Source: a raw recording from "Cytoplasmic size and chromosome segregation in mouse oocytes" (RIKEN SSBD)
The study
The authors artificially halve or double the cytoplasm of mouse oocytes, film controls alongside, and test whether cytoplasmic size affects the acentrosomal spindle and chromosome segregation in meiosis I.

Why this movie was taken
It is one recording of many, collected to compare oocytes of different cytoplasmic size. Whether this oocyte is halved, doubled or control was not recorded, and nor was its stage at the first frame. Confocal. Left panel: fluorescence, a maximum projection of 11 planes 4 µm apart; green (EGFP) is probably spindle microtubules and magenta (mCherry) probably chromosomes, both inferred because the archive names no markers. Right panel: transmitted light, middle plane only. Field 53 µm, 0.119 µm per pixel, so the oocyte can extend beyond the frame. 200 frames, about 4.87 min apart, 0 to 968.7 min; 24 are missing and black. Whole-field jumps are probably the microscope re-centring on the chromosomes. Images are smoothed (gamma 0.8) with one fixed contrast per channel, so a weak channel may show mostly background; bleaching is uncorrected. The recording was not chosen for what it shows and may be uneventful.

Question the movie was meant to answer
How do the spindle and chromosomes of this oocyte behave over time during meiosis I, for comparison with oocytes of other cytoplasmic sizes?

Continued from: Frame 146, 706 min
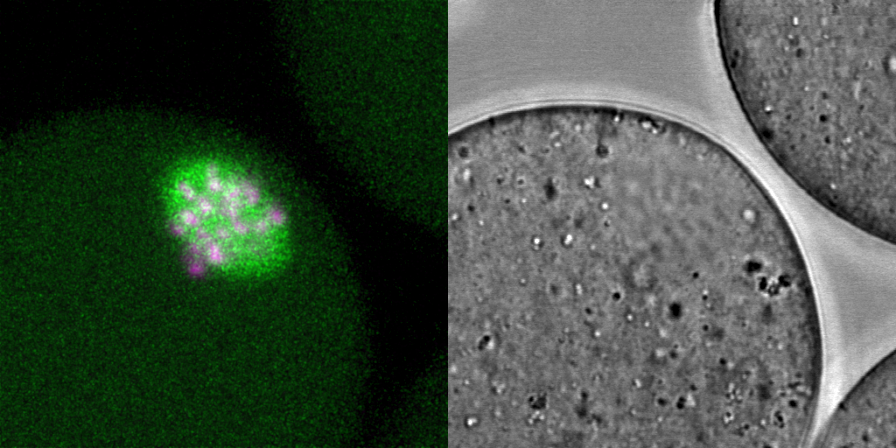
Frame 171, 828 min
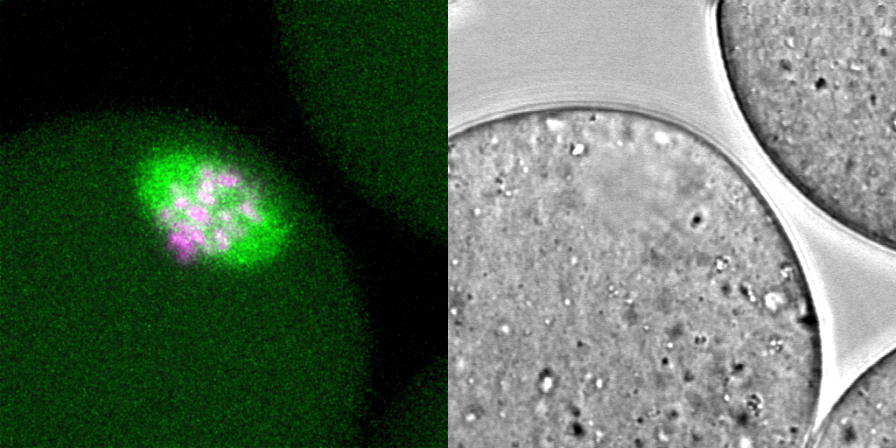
The neighbouring oocyte remains in probable metaphase, and its spindle turns from nearly end-on to a partly side-on view without beginning anaphase. At 745 min many separate chromosomes spread evenly through a rounded EGFP mass about 14 to 15 µm across. By 789 min the same spindle reads about 22 µm long, with broad microtubule poles flanking a narrower chromosome belt; it then partly tilts back, staying near 20 µm. Changing orientation explains most of this swing. The spindle is nevertheless about 2 µm longer than at 550 min, when the belt was just as narrow, so modest true growth is likely too.

The outlying chromosome seen at 706 min joins the rim by 745 min, but the mCherry clump returns at one end of the belt as the view turns, so overlap probably explains much of it.

Between 769 and 808 min dark granules slide about 5 µm along the cortex away from the spindle, while a deeper granule cluster barely moves. Local cytoplasmic flow, perhaps actin-driven, fits better than whole-cell roll. The spindle lies roughly parallel to the cortex, still about 10 µm away, and no polar body is visible.

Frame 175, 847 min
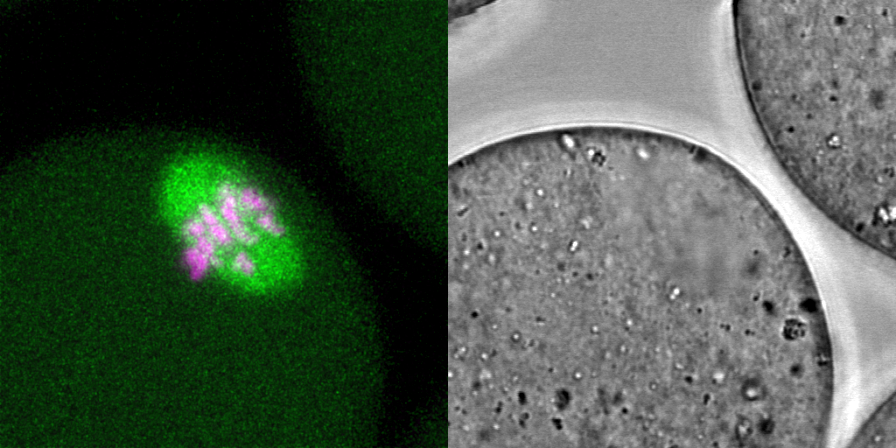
The neighbouring oocyte remains in probable metaphase, and its spindle turns closer to side-on, revealing chromosomes that look under tension. At 832 min separate bodies still spread broadly through the EGFP mass. By 842 to 847 min they fall into a narrower belt between two broad, microtubule-rich poles. The visible length edges from about 20 to 22 µm, which fits rotation, perhaps with a little growth.

By 847 min several chromosomes appear as rods about 4 to 5 µm long, parallel to the spindle axis, although some may be two bodies overlapping end to end. Homologues pulled toward opposite poles would look like this, but so do paired sister chromatids: in a sister recording, an oocyte that has made its polar body shows similar rods when its spindle is side-on. The chromosomes here are also smaller than the first oocyte's bivalents, with outlines near 3 µm² against nearly 4 µm². Together with the small polar-body-like cell seen earlier, this makes metaphase II arrest likelier than prolonged metaphase I, though not certain.

Alignment is imperfect: one body lies toward one pole, and the mCherry clump protrudes beyond the spindle's side, perhaps poorly attached. The spindle stays about 10 µm from the cortex, with no separated sets.

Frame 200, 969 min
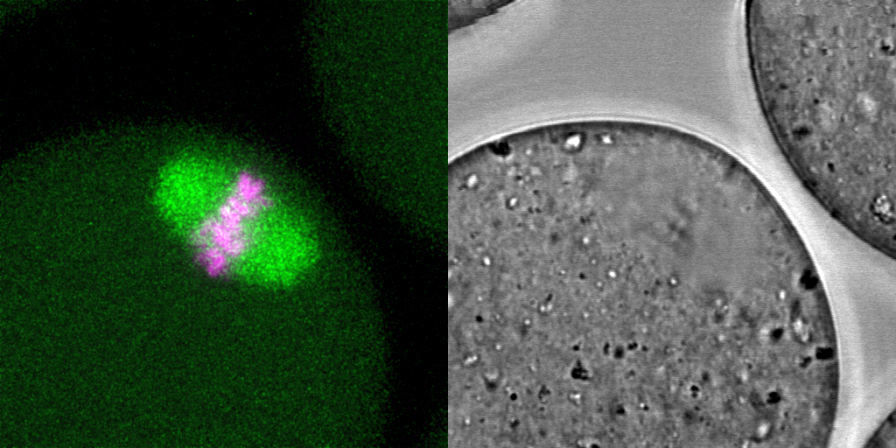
The neighbouring oocyte gathers its chromosomes into the tightest metaphase plate seen in this cell, yet does not enter anaphase before the recording ends. The belt narrows unevenly, from about 9 µm deep at 847 min to about 6 µm at 905 min, reopens to about 8 µm with one body toward a pole near 930 to 935 min, and is only 5 to 6 µm deep from 954 min, with no clear outlier. The spindle stays 21 to 22 µm long throughout, so changes of view alone do not easily explain this, and congression probably contributes. The outlying bodies and rim clump were therefore probably recoverable, and attachments are now better balanced between the poles.

The spindle is also about 3 µm longer than at 550 min, when the belt was nearly as edge-on, so it has probably grown modestly as well as turned.

The plate spans about 13 µm, its ends reaching slightly beyond the strongest EGFP. A tight plate held without anaphase fits metaphase II arrest, which in mouse eggs is maintained by Emi2 inhibiting APC/C until fertilisation (PMC1794241). A late metaphase I cannot be excluded. The spindle lies nearly parallel to the cortex, still 9 to 10 µm away, with no migration evident.

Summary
An oocyte builds its meiosis I spindle without centrioles: microtubules grow around the chromosomes, motors probably sort them into two poles, and checkpoint signalling holds off separation until attachments are stable. Marker identities are inferred.

The first oocyte starts with an intact nucleus and breaks down its envelope between 10 and 15 min. Microtubules gather at the chromatin by 34 min, bivalents are distinct by 49 min, and a bipolar barrel about 28 µm long stands by 166 min. The spindle then turns and tips repeatedly. Bivalents form a plate by 350 min, and some leave and rejoin it several times before a compact plate holds from 501 to 521 min. Anaphase I is clear at 531 min, and by 540 min the sets are 16 to 18 µm apart with the outer one about 5 µm from the cortex. This cell then leaves view before any polar body is seen.

From 550 min the movie follows a neighbour in probable metaphase, more likely II than I. Its spindle turns between end-on and side-on views and probably lengthens by about 3 µm, and its plate is tightest from 954 to 969 min, without anaphase.

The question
The movie answers the question partly. It covers the first oocyte's meiosis I from envelope breakdown (10 to 15 min) through bipolarity (127 to 166 min) and fluctuating alignment (195 to 501 min) to anaphase (531 to 540 min), about 515 min after breakdown. Two chromosome sets separate with no obvious laggard, but accuracy cannot be judged without chromosome counts, and polar body extrusion is not shown.

The size comparison cannot be made from this recording alone. The estimated diameter of about 54 µm, against 70 to 80 µm for normal mouse oocytes (PMC4728387), would suit a halved cell, but the treatment is unrecorded. The neighbour (550 to 969 min) is of similar size but adds little, because its start time is unknown and it has probably already finished meiosis I.

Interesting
1. Bivalents leave a good plate and return (350 to 501 min). Attachments may stay unstable for hours, perhaps through Aurora kinase correction. I am moderately sure, since tilt exaggerates offsets. Three-dimensional kinetochore tracking, with selective inhibition of each Aurora kinase, would test this.

2. The first oocyte enters anaphase with its spindle centre about 17 µm from the nearest visible cortex. The outer set then closes from about 11 to 5 µm in 10 min, while the midpoint between the sets moves to about 13 µm. Elongation and outward travel of the spindle both seem to contribute, in keeping with the actin-driven migration known to follow anaphase onset in other mouse oocytes (PMC6168559). I am fairly sure of the in-plane distances, but not of the cause or the depth. Full-volume imaging with membrane and actin labels, across cell sizes and with formin loss, would test it.

3. The neighbour's spindle rolls between views yet stays nearly parallel to the cortex, about 10 µm away, for over 400 min. Its chromosomes are smaller than the first oocyte's bivalents, and a polar-body-like cell about 20 µm across lies nearby from 424 to 545 min. Metaphase II arrest is therefore likelier than metaphase I. I am moderately sure, since the body's parent is not shown. Kinetochore counting, tracing that body to its oocyte, and securin or cyclin B reporters would decide it.

